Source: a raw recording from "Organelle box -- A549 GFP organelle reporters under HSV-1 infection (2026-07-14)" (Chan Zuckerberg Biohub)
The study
Live A549 human lung adenocarcinoma cells, each well carrying one GFP-tagged organelle marker, are left uninfected or infected with mCherry-tagged herpes simplex virus 1 (HSV-1) at MOI 3 and imaged by spinning-disk confocal every 3 h. The archive collects several markers so that organelles can be followed with and without infection.

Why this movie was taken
It is one uninfected control field (well B6) of 17 for this marker; 32 fields were infected. Top left: GFP-tagged ATP1B3, a plasma membrane marker, as a maximum projection that may not span the whole cell depth. Top right: label-free phase, one plane. Bottom left: the virus's mCherry channel, one plane; no virus was added here. Bottom right: Hoechst (DNA), one plane. Seven frames, 0 to 18 h, timed from virus addition to the infected wells; 0.351 µm per pixel. Fluorescence is shown at fixed contrast with gamma 0.7, and the brightest parts can saturate. Bleaching, drift and focus are uncorrected. Cells can move, divide or detach unseen between frames. The field was not chosen for what it shows.

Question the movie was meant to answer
Without virus, how do the ATP1B3 signal, cell shape, cell number and nuclei look over 18 h, and do they change, as a baseline for infected wells?

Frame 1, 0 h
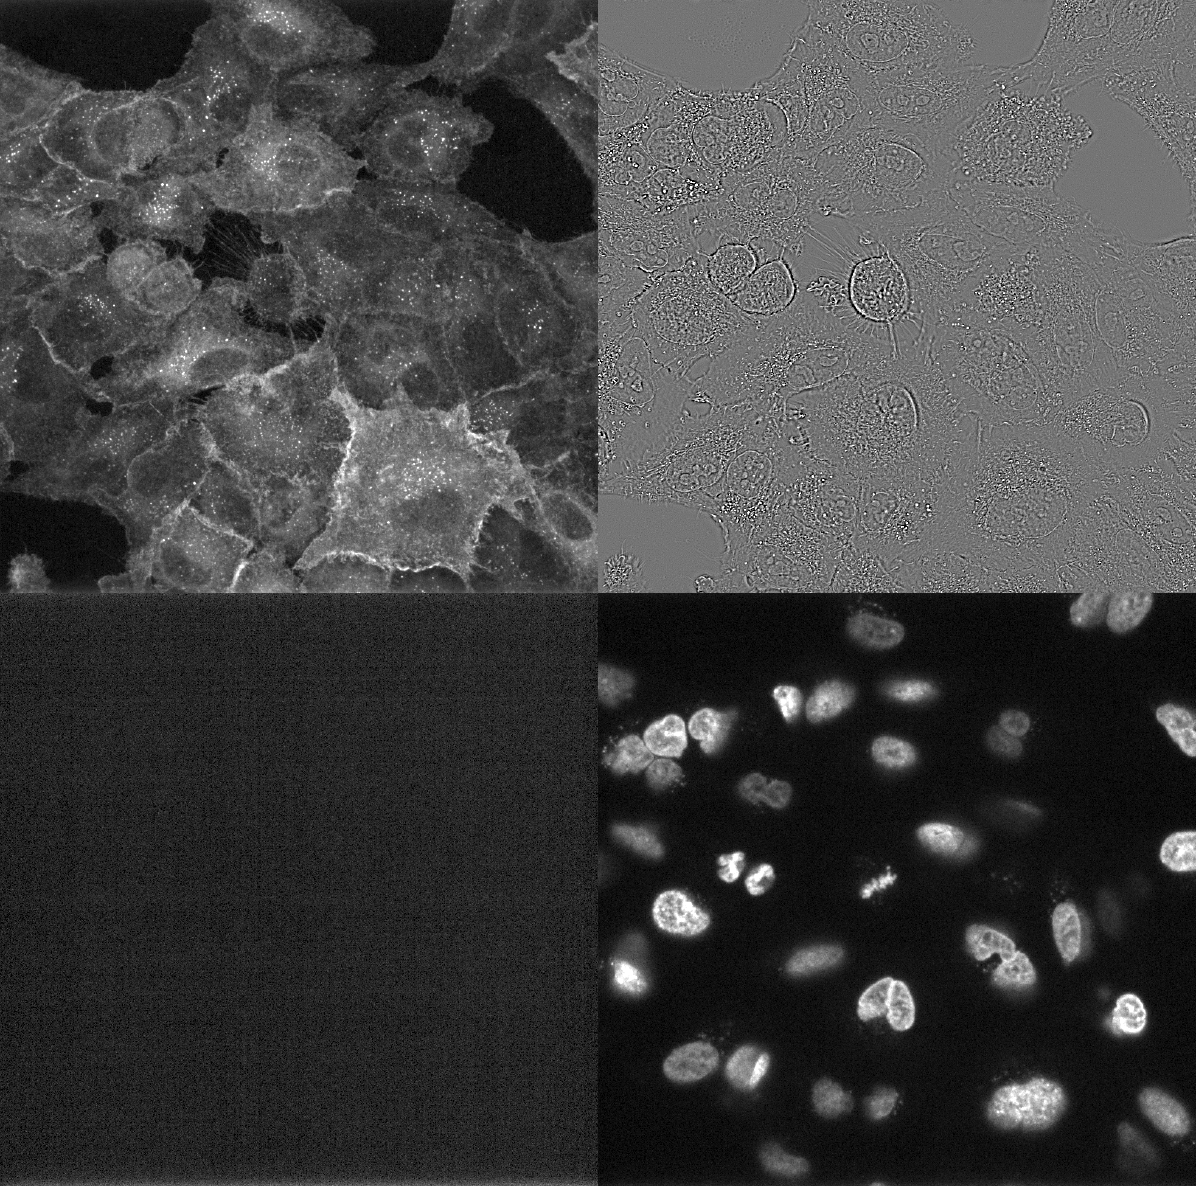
These A549 lung carcinoma cells are a growing, uninfected epithelial population, and the experiment asks how their surface membrane and growth look without HSV-1. ATP1B3 is the β3 subunit of the Na,K-ATPase. From other work, β subunits pair with the catalytic α subunit in the ER and help it fold and reach the plasma membrane, where the pump exports Na⁺ and imports K⁺. The tag therefore reports both the cell surface and the protein in transit.

Here ATP1B3 outlines cell borders, ruffled edges and fine processes, while bright puncta, many near nuclei, are probably endosomes, lysosomes or Golgi-derived carriers. Its level differs widely between neighbours, with one broad, spread cell much brighter, probably reflecting uneven expression of the tag. The cells form a patchy sheet with open gaps.

The population is cycling. One rounded cell holds its chromosomes in a metaphase plate seen edge-on, and stays anchored by thin retraction fibres. Nearby, two rounded cells pressed together contain small, compact, bright nuclei, fitting daughters finishing division. Most other nuclei are in interphase, and several are lobed or closely paired, which suggests irregular or multinucleate cells, although overlapping cells could look similar. The mCherry channel shows only background, as expected without virus.

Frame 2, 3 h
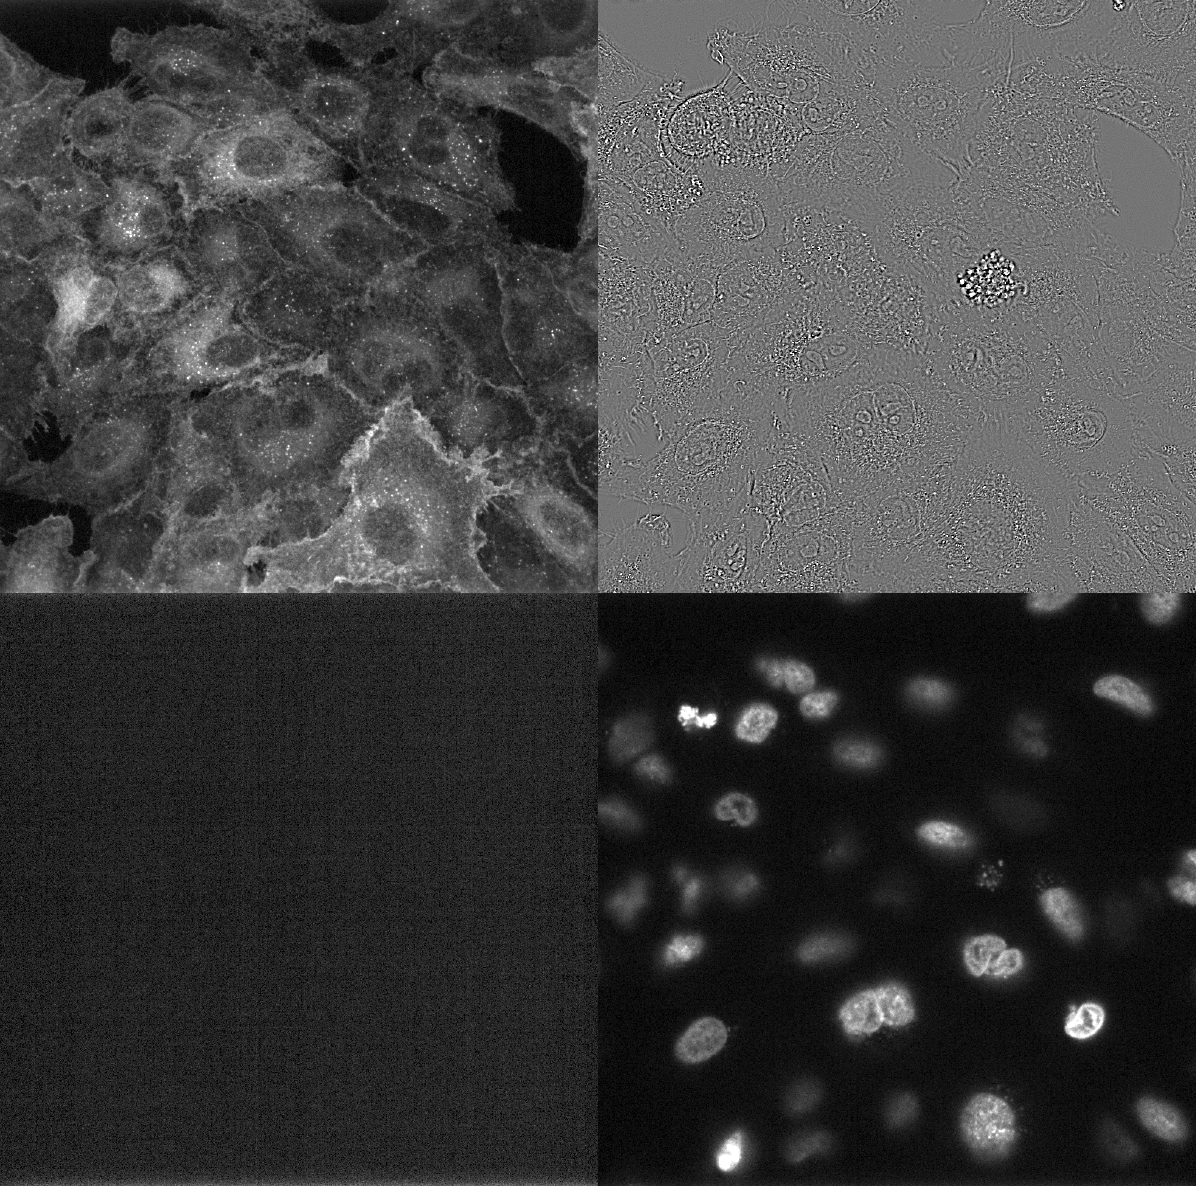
The sheet is closing its gaps as cells spread and migrate, and division adds to it. Cell-free area has fallen from about 11% to 6% of the field: ATP1B3-labelled cells now cover the central gap and have narrowed most peripheral ones, while the brightest cell has drawn in from a broad polygon to a tapered shape with ruffled edges, so its margins are being actively remodelled.

The metaphase cell has left mitosis. Its round body is gone and two faint nuclei lie near its former site, probably its daughters. The paired round cells have also flattened, supporting late division, and now carry strong cytoplasmic ATP1B3. Near the upper-left gap, a newly rounded cell holds bright, clumped chromatin, fitting prometaphase or a disordered mitosis, although early death could look similar.

A compact refractile granule cluster with tiny Hoechst specks suggests a dying cell's remains or clustered vesicles. Perinuclear ATP1B3, possibly ER or Golgi protein in transit, stands out more. Across the field its level near nuclei is unchanged, while signal farther out has fallen by about an eighth, so the balance has shifted; softer nuclei mean a focus change may contribute. mCherry stays at background.

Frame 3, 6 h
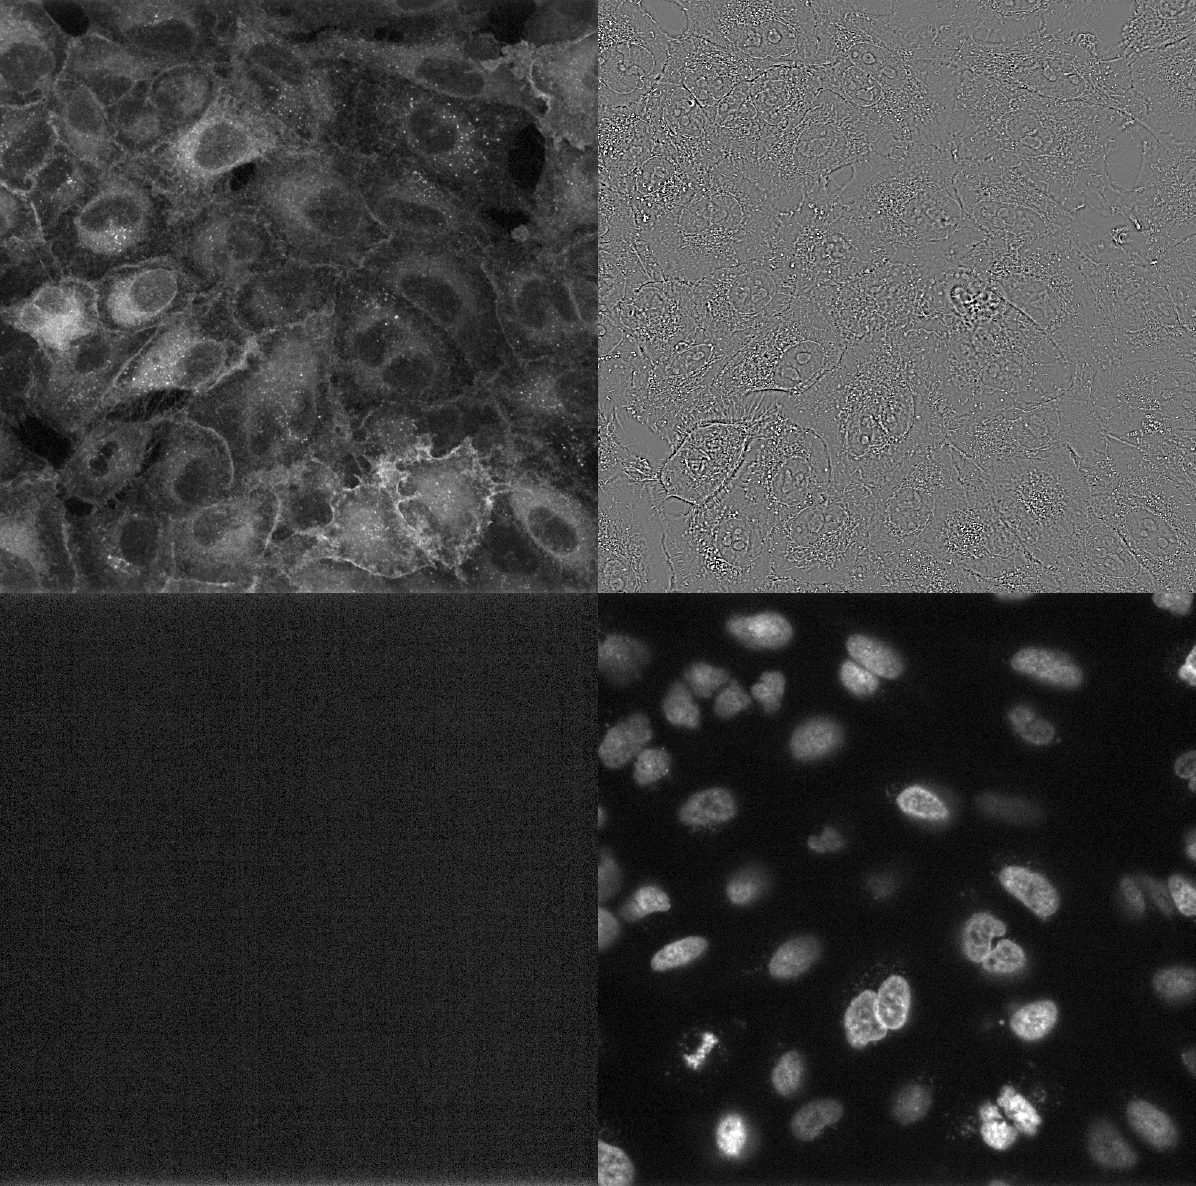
The uninfected population keeps dividing and filling space. The brightest ATP1B3 cell has probably divided: its single large nucleus is replaced by two compact, irregular nuclei lying close together, and two adjoining ruffled cells now carry the strong signal. Daughters inherit the parent's membrane and tagged protein, which would explain their shared brightness.

Near the lower-left gap, an interphase cell has entered mitosis. Its chromosomes form an uneven plate, probably late prometaphase or metaphase, and ATP1B3-labelled fibres span the adjacent gap. The earlier rounded cell with clumped chromatin is gone; several small nuclei near its site favour completed division over death, though the daughters cannot be assigned.

Cells have closed the upper-left gap and narrowed the right-hand one, leaving about 2% of the field bare. Mean ATP1B3 signal over cells has dropped by nearly a fifth since 3 h without virus; spreading, trafficking, bleaching or focus could each contribute. A central nuclear pair has stayed together as two distinct nuclei, supporting binucleation. The refractile granule cluster has shrunk and lost its Hoechst specks, perhaps through clearance or a focus change. mCherry remains at background.

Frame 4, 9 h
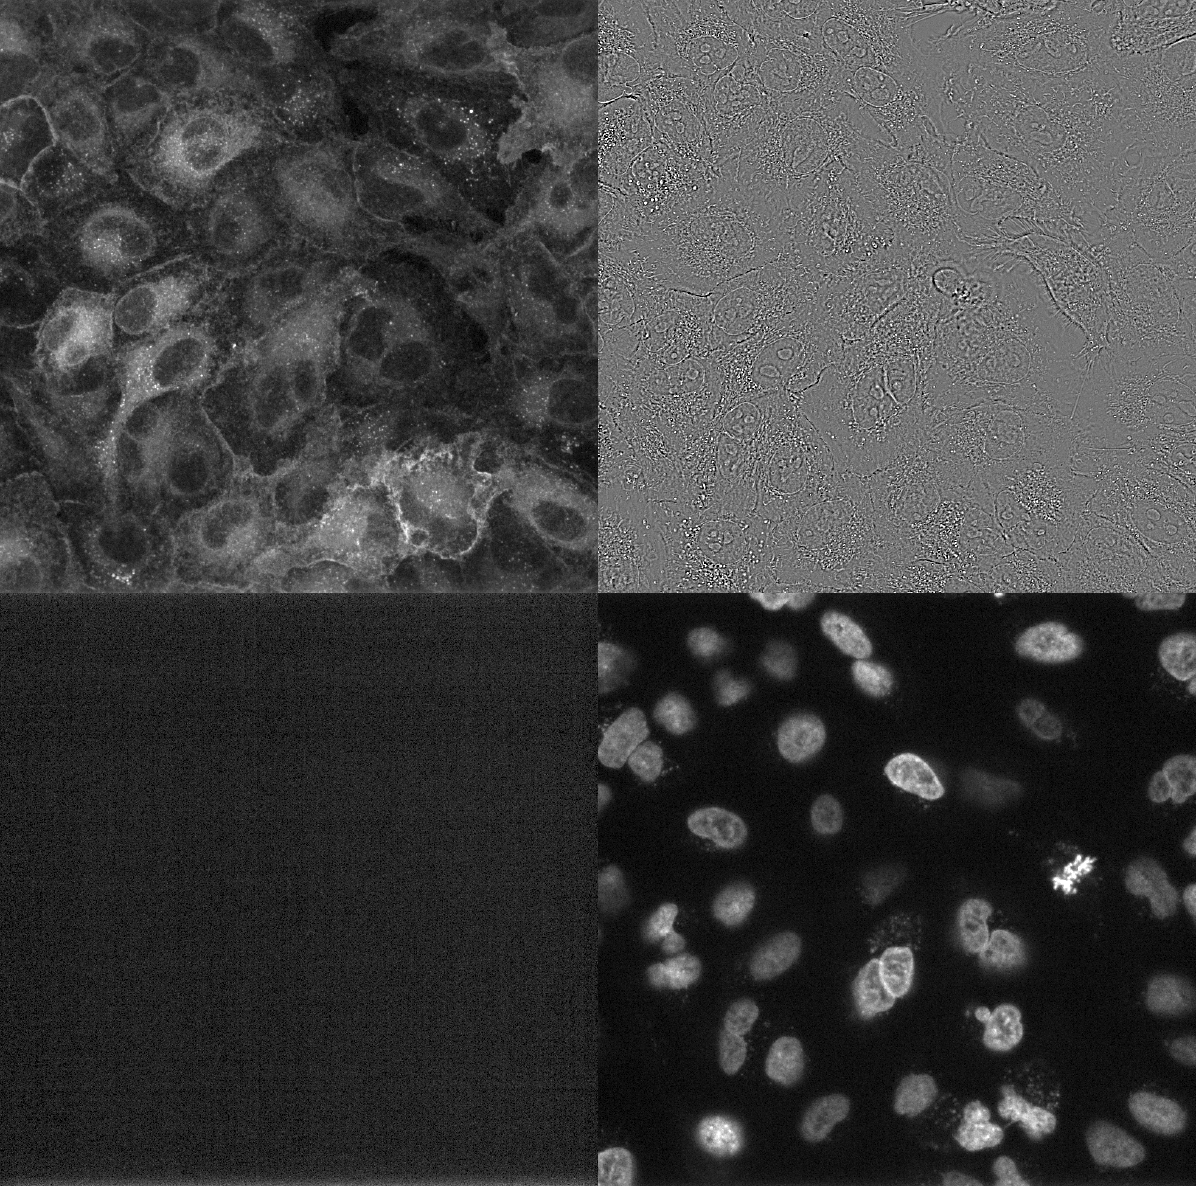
The uninfected population is still cycling, and one cell right of centre has gone from interphase into mitosis. Its large nucleus is replaced by bright, ragged condensed chromosomes, probably prometaphase or early metaphase. The cell has pulled in its margins, leaving fine, probably retraction, fibres and reopening space beside it, as rounding cells do when they dismantle most adhesions.

The earlier mitotic cell near the lower-left gap has probably divided, since its plate is gone and two touching interphase nuclei lie close by. Neighbours have closed that gap, one by stretching a long ATP1B3-labelled process, and the ruffled upper-right cell has advanced over its gap.

The brightest cell's presumed daughter nuclei have moved apart to about 18 µm but remain lobed, with chromatin drawn out between them, possibly a bridge. A nearby nucleus now carries a bud or micronucleus. It was probably the one already folded at 0 and 3 h, and a small Hoechst body lay beside it at 6 h, so its irregularity is not new; it shows that such shapes occur without virus. Hoechst specks beside several nuclei are probably mitochondrial DNA or dye in lysosomes. ATP1B3 keeps its border and perinuclear pattern, and mCherry stays at background.

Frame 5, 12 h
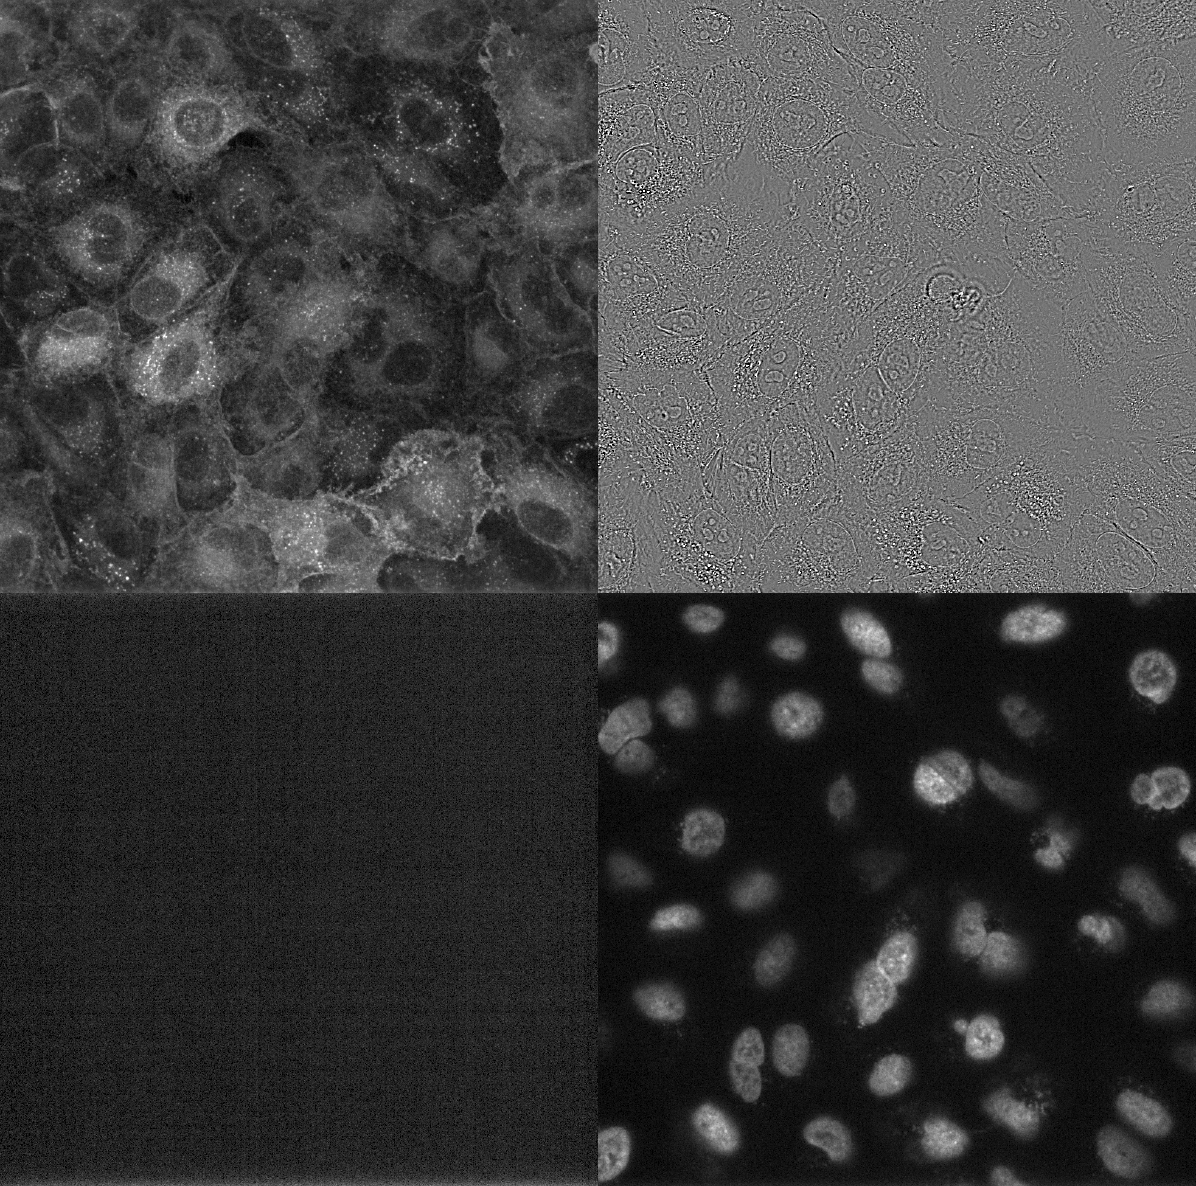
The sheet has all but closed: bare area has fallen to about 0.1% of the field, from 11% at 0 h. The cell in prometaphase or early metaphase at 9 h has probably completed division: its condensed chromosomes are gone, and two small, irregular interphase nuclei with cytoplasmic Hoechst specks flank the site. The cells there have respread over most of the space opened by rounding, consistent with daughters rebuilding adhesions after mitosis. No condensed mitotic figure is visible now, but 3 h sampling can easily miss one.

The lower-left cell has withdrawn its long ATP1B3-labelled process and become more compact, with bright perinuclear puncta, so that extension was temporary. Several other cells also show prominent puncta, perhaps endosomes or lysosomes, though focus may contribute. The ruffled upper-right cell has advanced slightly.

The brightest cell's presumed daughter nuclei have separated to about 27 µm and look less lobed, yet a faint Hoechst thread now spans the space between them, suggesting a chromatin bridge left from their division. Elsewhere, a round nucleus now shows a straight cleft, either a deep fold or two nuclei pressed together, while the budded nucleus keeps its probable micronucleus. The refractile cluster persists, weakening the idea of clearance. mCherry stays at background.

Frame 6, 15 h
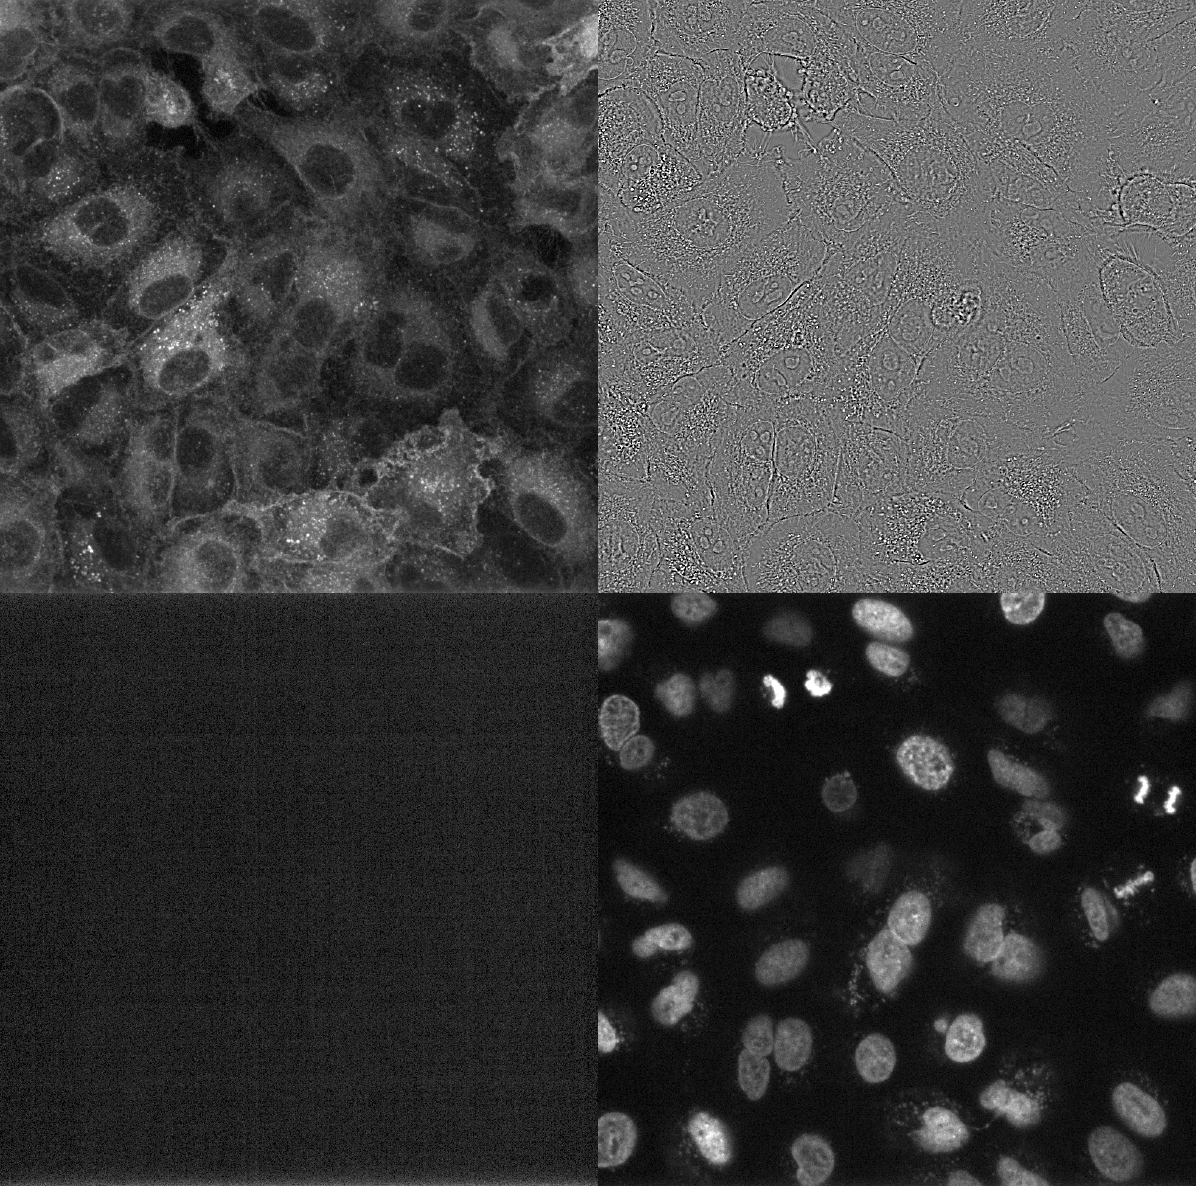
Three cells have entered mitosis since 12 h, when no condensed figure was visible, so this uninfected population is still cycling in a nearly closed sheet. In the upper left, the cell with a round interphase nucleus and strong perinuclear ATP1B3 has become two compact ATP1B3-bright bodies, each with condensed chromatin, fitting late anaphase or telophase. Its rounding has reopened a gap crossed by fine fibres.

Near the right edge, a rounded cell holds two parallel chromosome bars, a bipolar anaphase. It lies where a lobed or paired nucleus was, so such a nucleus can probably still divide in two. Below it, another cell has an uneven, edge-on metaphase plate. Three at once need not mean synchrony in so small a field.

The cleft nucleus is now one smooth oval, so the cleft was probably a fold. Its coarser chromatin could be early prophase, but many nuclei look sharper, suggesting a focus shift. The probable micronucleus persists, and mCherry stays at background.

